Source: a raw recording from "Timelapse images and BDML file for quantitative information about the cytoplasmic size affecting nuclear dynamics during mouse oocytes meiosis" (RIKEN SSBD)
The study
The authors filmed mouse oocytes with normal, experimentally halved or doubled cytoplasm through meiosis I by 3D confocal microscopy, to test whether cytoplasm size affects the acentrosomal spindle and chromosome alignment.

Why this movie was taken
It is one recording of a kinetochore-tracking series, here a control with normal cytoplasm volume, for comparison with altered volumes. Magenta is chromosomes (H2B-mCherry); green is kinetochores (2mNeonGreen-CENP-C). The spindle is unlabelled and may lie side-on, tilted or end-on. The single panel is a 27 µm field around the chromosomes, smaller than the cell, at 0.104 µm per pixel. There are 151 frames, listed as 3 min apart, 0 to 450 min from the first frame; nuclear envelope breakdown time is not recorded, and the movie may cover only part of meiosis I. Each frame is a maximum projection of 17 planes 1.5 µm apart, lightly smoothed, with fixed contrast per channel, so depth is lost and kinetochores can overlap. Segments were joined and reversed to play forward (order inferred). Black edge strips appear to be drift-correction padding.

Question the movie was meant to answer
How do chromosomes and their kinetochores move and become arranged over time in an oocyte of normal cytoplasm volume?

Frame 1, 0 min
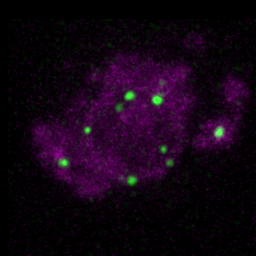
The system is the meiosis I chromosome machinery of a mouse oocyte: 20 bivalents, each a pair of homologous chromosomes joined by crossovers and sister cohesion. CENP-C marks the kinetochores, and each bivalent normally presents two fused sister pairs, one per homologue, so about 40 units would be visible if all were separate. Without centrioles, the oocyte builds its spindle from many microtubule-organizing centres. Bivalents typically gather around the forming spindle, move to its equator, and stretch as their homologous kinetochores attach to opposite poles, often after several rounds of error correction. This control recording follows that sequence at normal cytoplasmic volume, as the reference for halved or doubled cells.

At present the chromosomes look largely uncondensed and not yet individualized. H2B is faint and diffuse across a region more than 20 µm wide, about the size of an oocyte nucleus, with a separate patch on one side. Only about ten CENP-C foci of unequal brightness are clear, far fewer than 40, so many centromeres are probably still clustered, as they are at chromocentres in prophase-arrested oocytes, although projection overlap and dim foci also lower the count. No plate or paired arrangement is visible. This fits a late germinal vesicle, before or near envelope breakdown, but the envelope is unlabelled, so that staging is inferred.

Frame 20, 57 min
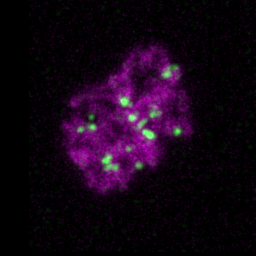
The oocyte most likely breaks down its nuclear envelope late in this interval, and its chromatin collapses into a compact mass. Until 39 min, H2B stays spread over more than 20 µm, while condensation gradually opens gaps between chromatin territories. Part of it outlines a rounded body about 10 µm across with CENP-C foci along its rim, probably the nucleolus, around which centromeric chromatin commonly gathers in oocytes. By 48 min that outline has gone and the chromatin spans only about 15 µm, with brighter H2B; it changes much less by 57 min. This abrupt step supports the earlier germinal-vesicle staging and places breakdown around 39–48 min, though the envelope is unlabelled.

Centromere clusters also seem to be loosening: some foci elongate by 30–39 min, and about 15 or more, several in small groups, are now distinct. Individual bivalents remain unresolved. Condensation and loss of nuclear anchorage probably drive the gathering, perhaps helped by early microtubules or actin; no plate has formed.

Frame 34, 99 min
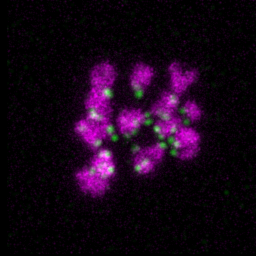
The oocyte's chromatin resolves into compact chromosome bodies, and its centromere clusters come apart. This fits the early prometaphase that follows the inferred breakdown. Between 57 and 72 min, thick H2B-marked arms emerge from the mass and the CENP-C clusters divide into smaller foci. The largest cluster is still together at 72 min but largely dispersed by 78 min. From then on the arms shorten and thicken, probably through condensin-driven compaction, and gaps widen between bodies although the whole group stays roughly 13–15 µm across. About 25–30 foci are now distinguishable, nearer the expected 40; overlap probably hides the rest.

By 99 min the chromosomes loosely surround a chromatin-poor centre. Many kinetochores face it while several arms point outward. In other mouse oocyte studies, microtubules growing into a central ball push arms outward and gather chromosomes around it; that is probably starting here, with microtubules unseen. No plate or consistent stretching of homologous kinetochore pairs is evident, so stable bipolar attachment cannot be inferred.

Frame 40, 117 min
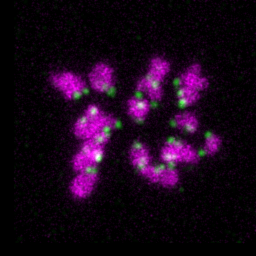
The chromosomes now spread outward around the chromatin-poor centre, probably because a growing microtubule ball pushes their arms away. The group widens from about 13 to 18 µm along one axis but only slightly along the other, and gaps open between bodies that touched at 99 min. The spread is uneven: a small body beside the group moves out by 108 min, and another separates from the neighbouring chromosome column mainly between 108 and 114 min.

Many outer bivalents keep their CENP-C foci on the inward side with arms pointing out, strengthening the earlier reading. In other mouse oocytes, this arrangement leads to a belt around the early spindle, with chromokinesins such as Kid probably pushing the arms. Here the ring is incomplete, and a few chromosomes still overlie the middle, perhaps above or below the ball. Reorientation in depth could also account for some of the widening.

Several outer bivalents have both foci close together on one side, not pulled apart across the chromosome, so stable biorientation is still not evident.

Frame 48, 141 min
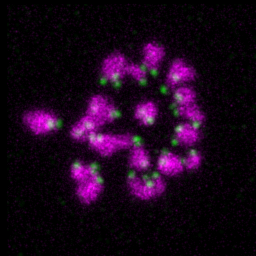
The chromosomes sort further into a belt, probably around an enlarging microtubule ball, and the first stretched bivalents suggest that homologous kinetochores are being pulled different ways. Bivalents that were scattered at 117 min now form a near-continuous arc around much of the chromatin-poor space, with most CENP-C foci facing inward. The left column breaks up as one body leaves it and joins the lowest chromosome by 138 min. One bivalent still lies over the middle, probably above or below the ball.

One bivalent in that column extends toward the centre from 126 min and, by 138–141 min, spans about 5 µm with CENP-C foci at opposite ends. Another at the top of the arc draws out thinly by 123 min, stays drawn out to about 135 min, then shortens by 141 min. This probably reflects provisional attachments gaining and losing tension, although overlap makes some foci hard to assign.

The outlying bivalent moves outward, mainly by 132 min, with both foci still facing inward. Outward pushing on its arms is a plausible cause. There is still no plate or common stretch axis, so bipolarity is not established.

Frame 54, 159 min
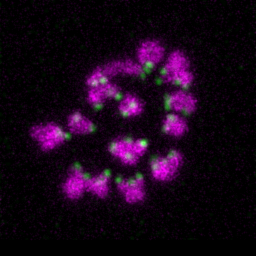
More bivalents now come under tension, but along differing axes, so attachments are probably still being tested on a spindle without settled poles. The bivalent that stretched at 141 min leaves the left column by 147 min and shortens from about 5 to 3–4 µm, yet keeps CENP-C foci near opposite ends. A neighbour elongates almost at right angles to it, forming a T at 150–156 min, before the two overlap at 159 min.

At the upper left, a thin chromatin strand draws out from 144 min and persists as an arc about 5 µm long, with foci near both ends. It is probably one strongly pulled bivalent, although overlap leaves this uncertain.

The bivalent over the middle approaches the right arc by 147–150 min, then retreats, consistent with changing attachments or movement of the whole ball. The outlying bivalent no longer moves away; a small body from the left column joins it. Most peripheral kinetochores still face inward, and the belt has not become a plate.

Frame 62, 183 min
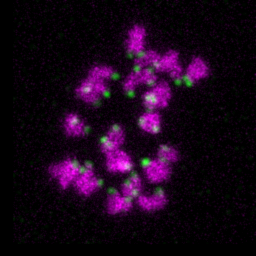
The bivalents keep changing position and orientation without settling into a plate, probably because many attachments remain provisional while the spindle axis is unsettled. The two central bivalents last seen overlapping lie side by side at 168 min, turn nearly upright by 171 min, merge into a round projected mass at 174 min, then lie one above the other at 180–183 min. Attachment turnover, or rotation of the underlying microtubule ball, could do this.

The upper-left strand shortens from 168 min and no longer bridges the gap by 180 min, consistent with lost tension, though its identity stays uncertain. The left outlier shifts about 4 µm around the periphery to join the lower-left chromosomes by 174 min, while its former neighbour barely moves. Conversely, an upper-right bivalent separates outward by 177–180 min, both CENP-C foci facing inward, as outward arm pushing would predict.

The group's greatest span stays near 20 µm while its narrowest width changes only from about 14 to 13 µm. The bivalents are therefore redistributing around the ball rather than being carried apart, and nothing here shows spindle elongation; biorientation remains unproven.

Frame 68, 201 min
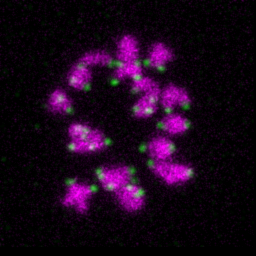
Several bivalents now hold homologous kinetochores apart along a shared direction, the first sign in this movie that biorientation is beginning around a common spindle axis. The right-hand bivalent's CENP-C foci separate from about 1.5 to 2.5–2.7 µm by 186–189 min, then stay at opposite ends through 201 min. The upper central bivalent swings from steep to nearly parallel with it by 195–198 min, stretching to nearly 4 µm, before overlapping a left-hand chromosome. Two more bivalents below the right-hand one show similar end-to-end foci, so opposing pulls probably now outlast the earlier transient stretches.

This axis runs across the group's long dimension, which stays near 20 µm. The long dimension may therefore be a widened chromosome belt around the future spindle equator, as described in other mouse oocytes (PMC12457643). As the central bivalents move to the sides, the chromatin-poor centre opens.

Progress is uneven: upper bivalents still reshuffle, and some, including the arched one at the upper left from 195 min, have both foci facing inward. There is no compact plate.

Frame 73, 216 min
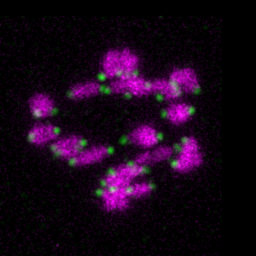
More homologous kinetochore pairs now come under opposing tension along a shared axis, probably as the microtubule mass elongates into a bipolar spindle. Several bivalents on both sides of the group lie nearly parallel with CENP-C foci at opposite ends. The lower-left one emerges from an overlap at 204 min and stays stretched at about 4–4.5 µm, while the inner right-hand pair separates from about 3.1 to 3.9 µm.

The group widens along this same axis from about 16 to 22 µm by 210 min, then narrows to about 18 µm as outlying bivalents move back in. This weakens my 201 min suggestion that the group's long dimension was the belt. Spindle elongation carrying chromosomes on its surface fits better, though tilting could contribute.

Correction probably continues: the lower-right bivalent, end-to-end through most of the interval, appears turned with its foci inward at 216 min, although overlap obscures identity. Upper bivalents and the lower outlier, which joins its neighbours by 213 min, still have inward-facing foci. No plate has formed.

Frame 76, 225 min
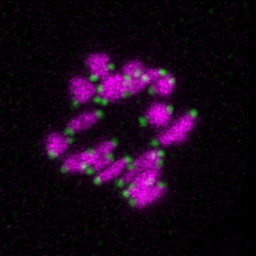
The spindle probably turns as a unit while most bivalents stay bioriented. Stretched bivalents on opposite sides of the group swing in the same direction by about 15–20° between 216 and 225 min, yet their CENP-C foci remain end-to-end and the bivalents stay nearly parallel. That coordinated turn is easier to explain by rotation of the microtubule array or whole cell than by independent loss and remaking of attachments.

The lower-right bivalent, turned with its foci inward at 216 min, bends into a curve at 219 min, then straightens along the common axis. Its foci separate from about 3 to 5 µm by 222 min and hold there at 225 min, consistent with corrected attachment and opposing pulls.

The central bivalent shifts outward to the right-hand side, so the chromatin-poor centre opens again. The group contracts slightly along the shared axis, perhaps early congression, but tilt could contribute. Upper bivalents remain crowded, some with inward-facing foci, and there is no plate.

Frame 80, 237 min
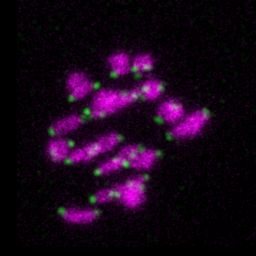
Bioriented bivalents keep their tension while spreading apart around the spindle, so attachment is now outpacing congression. The lower bivalents separate into nearly parallel rods by 228–231 min, most with CENP-C foci at opposite ends, and their shared axis turns only slightly.

One bivalent emerges from the lower cluster at 228 min and detaches by 231 min, its foci already end-to-end. It ends several micrometres from its nearest neighbours, its foci still about 4 µm apart. By 237 min its chromatin bows away from the group, as expected if kinetochore fibres pull both ends toward poles while the arms are pushed outward; tilt could add to the curve. Its release therefore need not mean lost attachment.

Upper crowding also eases. One bivalent separates by 231 min and lies beside another outlier at 237 min, their visible foci mainly facing inward, so biorientation there is unproven. The group no longer contracts along the common axis, weakening my suggestion at 225 min of early congression; there is still no plate.

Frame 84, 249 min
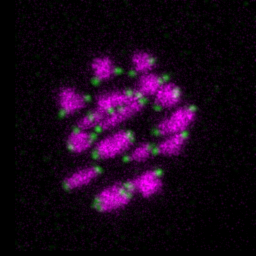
The bivalents now draw inward along the spindle axis while keeping homologous kinetochores apart, which looks like early congression. The group shortens along that axis from about 19 to 16.5 µm, with little change across it and little rotation. The lower outlier, isolated at 237 and 240 min, rejoins its neighbours by 243 min and turns into the shared axis. The right-hand outlier stays out, its CENP-C foci separating from about 4.7 to 5.4 µm at 243 min, then moves in by 249 min with its foci closer again. Tilt could still contribute.

Movement is not all inward: two lower bivalents overlapping at 243 min slide apart along the axis by 246 min without losing end-to-end foci. Unequal pulling or arm forces could shift an attached bivalent this way.

The two upper bivalents unproven at 237 min now probably biorient. By 243–249 min their foci lie about 2.5 µm apart along the shared axis, while chromatin bulges outward. There is still no plate.

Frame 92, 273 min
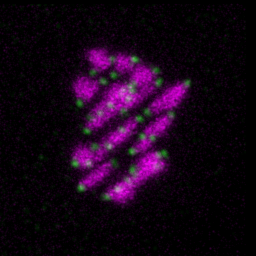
The bivalents remain bioriented but are still finding their positions along the spindle, so congression is incomplete. Two bivalents that overlap near the centre, with CENP-C foci paired at both ends at 249–252 min, slide out of register by 258 min and stay offset by about 2 µm at 273 min, drawn out in a thin chain. The lower bivalents likewise line up end to end, and one right-hand bivalent shifts toward a smaller neighbour after 270 min. Homologous foci stay at opposite ends throughout, reaching about 5 µm apart in the right-hand bivalent, so the sliding probably reflects changing pole-directed or arm forces rather than lost attachment.

The shared axis turns by about 10°, mostly after 264 min, with the bivalents still nearly parallel, again suggesting whole-spindle or cell rotation. The upper bivalents move closer together, and their foci remain along this axis while chromatin bulges outward.

The group shortens along the axis from about 16 to 13.5 µm by 264 min, then lengthens again to about 15 µm by 273 min. Homologous foci do not draw closer during the shortening, so the bivalents probably do move inward, with tilt an unlikely cause. This continues the early congression seen at 249 min, but the gain is not held and there is no plate.

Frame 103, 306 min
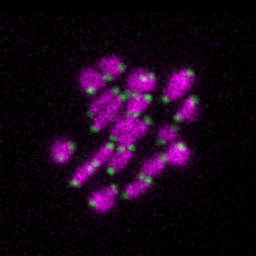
The bivalents stay bioriented but keep redistributing along and around the spindle, so attachment still outpaces congression. The group lengthens along the shared axis from about 16 to 19–20 µm by 294 min, then draws back to about 17.5 µm. This mostly undoes the inward movement seen at 249 min, although tilt could contribute.

One left bivalent leaves its neighbours by 279–285 min and remains apart, its chromatin bulging outward; outward arm forces probably keep it at the periphery. Two right-hand bivalents slide nearly side by side by 285 min, draw out into a chain by 288 min, and separate by 294 min. Their CENP-C foci stay at opposite ends, again suggesting changing force balance rather than lost attachment.

The upper cluster crowds at 285–288 min, then opens. The upper-right bivalent's foci, nearly 6 µm apart at 294 min, are under 4 µm apart by 306 min, through reduced tension or tilt. There is still no plate.

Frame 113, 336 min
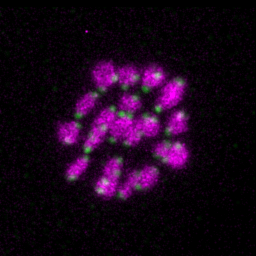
The spindle probably tips partway toward the viewer, so most bivalents foreshorten together while staying bioriented. Across the array, homologous CENP-C foci draw in from typically about 3.5 µm apart to about 2 µm at 327–330 min, yet they remain end to end along much the same shared axis. So many bivalents shortening at once is easier to explain by tilt than by separate losses of tension, and the partial recovery to about 2.5 µm by 336 min suits a spindle that rocks. The group shortens along the axis from about 17.5 to 15 µm by 324 min, then stays near 16 µm, with little change across it. Tilt would do this too, so renewed congression is not shown.

Some rearrangement continues. The lower outlier rejoins a neighbour by 330 min, and the left one lies close to the array by 336 min, although projection could bring them together. The left-hand chain separates by 327 min; its inner bivalent moves toward the centre while the outer one stays at the edge, each keeping CENP-C foci at opposite ends.

By 336 min most outer bivalents encircle a crowded central group. Aligned pairs argue against a fully end-on view, and a compact plate is still not evident.

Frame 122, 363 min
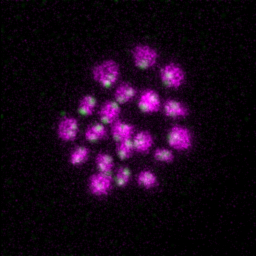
The spindle most likely turns further until we look nearly along its axis, so bivalents pulled toward opposite poles appear end-on. Across the whole group, rods become round bodies, most markedly at 345–348 min, and homologous CENP-C foci draw together over the chromatin. The bright right-hand bivalent's foci go from about 3.6 to 1.2 µm apart. Simultaneous loss of tension could also bring foci together, but such coordinated foreshortening without scattering favours rotation of the spindle or whole cell.

Overlapping neighbours separate, including a small bivalent from the large right-hand one by 348 min and, more slowly, the central cluster. By 363 min about 20 bodies can be counted, the full bivalent complement, spread over roughly 14 by 16 µm. Their limited overlap, with bivalents inside as well as around the edge, would suit a broad plate seen face-on, but depth along the spindle is lost, so alignment remains unproven.

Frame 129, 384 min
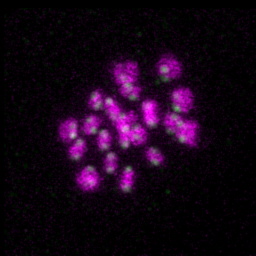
The spindle probably swings as a whole while still viewed at a steep angle, and the bivalents come back into partial side view with their attachments intact. Bivalents across the group elongate again from about 369 min, and their CENP-C pairs turn together in the same direction, by roughly 130° between 369 and 384 min. Yet neighbours largely keep their relative positions, and the group rotates only modestly. Swinging of the poles around a nearly end-on view would do this: a small change in tilt then greatly changes the projected axis.

The bright central bivalent's foci go from about 1.2 to 2.7 µm apart by 381 min, then back to about 1.8 µm by 384 min, staying at opposite ends. Similar changes elsewhere support foreshortening, not tension loss, at 363 min. What turns the spindle or cell is not visible.

The bivalents remain spread over about 15 µm both ways, with several overlapping in the centre. A compact plate is still unproven, and no homologues have separated.

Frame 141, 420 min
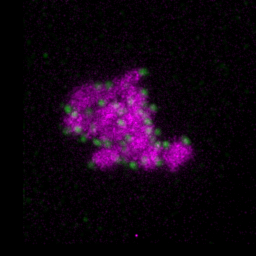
The spindle keeps turning until it lies side-on, and the bivalents then congress into the most compact array so far, probably an imperfect metaphase I plate. The shared axis swings on in the same direction as before, by about 40–45° between 384 and 393 min, making roughly a half-turn since 369 min. The poles have therefore probably tipped past end-on rather than rocking back. By 396 min the bivalents lie nearly parallel, drawn out into rods with CENP-C foci at opposite ends. They are still staggered along the spindle axis, so the face-on plate I considered at 363 min had probably not formed.

From about 402 min the array shortens along that axis, from about 16 to 11 µm, while it widens slightly across it. The lowest bivalent, still apart at 408 min, reaches the group by 420 min. Individual bodies merge in projection, as expected when a plate is seen edge-on, and many foci now line two opposite edges, often just beyond the chromatin. Opposing kinetochore fibres probably pull homologues poleward while congression forces bring bivalents toward the equator.

Tilt could contribute to the shortening, but side-on rods before it favour real congression. One bivalent stays at the plate's end and another projects along the axis. No separation of homologues is evident.

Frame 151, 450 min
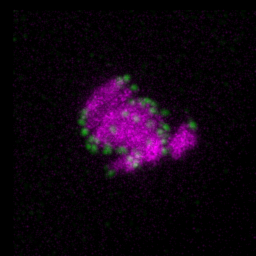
The bivalents settle further into a side-on metaphase I array, with homologues pulled toward opposite poles but still joined. At 426–435 min gaps open between parallel rods, yet the array stays about 10–12 µm long along the spindle axis, so the compaction reached at 420 min is genuine and holds. By 450 min it is shorter still, about 9–9.5 µm.

Congression continues unevenly. The upper bivalent that projected at 420 min draws in by about 435 min, and a lower one, displaced at 426–429 min, rejoins by 441–444 min. Another juts toward the lower pole at 435 min and only partly returns. By 450 min the central chromatin is continuous and CENP-C foci form two opposing rows at its edges, as expected if kinetochore fibres oppose crossover links and cohesion. The upper-left bivalents also appear longer, reaching about 6 µm between end foci, through greater tension or less tilt.

The plate remains imperfect: one bivalent lies apart toward each pole. The movie ends about 400 min after inferred envelope breakdown, with no homologue separation; in other mouse oocytes, anaphase I often comes later.

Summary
A mouse oocyte assembles its meiosis I spindle without centrioles, so its bivalents must find opposite poles while those poles are still forming. At 0 min the H2B-marked chromatin is diffuse and about ten CENP-C foci are clear, probably because centromeres are clustered in the germinal vesicle. Abrupt chromatin gathering suggests envelope breakdown at about 39–48 min. Clusters then disperse and chromosomes compact by 99 min. From 117 to 159 min, bivalents spread into an incomplete belt with most kinetochores facing inward, probably around a microtubule ball. Some stretch temporarily along differing axes, consistent with error correction.

A shared axis appears around 186–201 min, when homologous kinetochores begin to stay at opposite ends, and dominates by about 207 min. Most bivalents look bioriented by about 249 min, but they keep shifting along and around the spindle; an inward step by 264 min is not held. Probable whole-spindle or cell turns, starting with a partial tilt at about 324 min and lasting until 393–396 min, complicate the view. Congression is clearest from 402 min, when the array shortens along the spindle from about 16 to 11 µm by 420 min, giving an imperfect metaphase array by 450 min. No homologues separate.

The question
The movie partly answers it. It shows the order of arrangement well: clustered centromeres (0 min), a belt with mainly inward-facing kinetochores (159 min), nearly parallel bivalents with end-to-end CENP-C foci (225 min), a dispersed but still largely bioriented array (336 min), and two opposing kinetochore rows flanking merged chromatin (450 min). Biorientation therefore precedes compact alignment by roughly three hours in this oocyte.

Exact distances, alignment timing and pole positions are less certain because depth is lost and the spindle is unlabelled and turns. At least one bivalent still lies apart at 450 min, and anaphase is not recorded. One control cannot show a cytoplasm-size effect; matched halved and doubled oocytes are needed.

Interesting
1. Bivalents hold opposing tension away from the group, some with arms bowed outward (237 and 306 min), and slide without losing end-to-end foci. Stable attachment may not ensure central positioning, with arm forces and fibre lengths setting position. I am fairly confident of the behaviour, less of the cause. Track kinetochores in 3D with labelled microtubules, and deplete Kid.

2. Centromere clusters persist after inferred envelope breakdown, the largest until 72 min, and largely disperse by 78 min. Their release may require microtubule pulling or condensin remodelling, and may limit early capture. Confidence is moderate because breakdown is inferred. Add an envelope marker, then compare nocodazole treatment with condensin depletion.

3. Bivalents foreshorten at 345–348 min, then their axes swing together through roughly a half-turn between 369 and 393 min, as if the poles tipped past end-on. Spindle rotation could reflect weak anchoring or cytoplasmic actin forces. I am fairly confident of a coordinated turn, but whole-cell rotation remains possible. Image poles and cortical landmarks together, with and without actin inhibition.

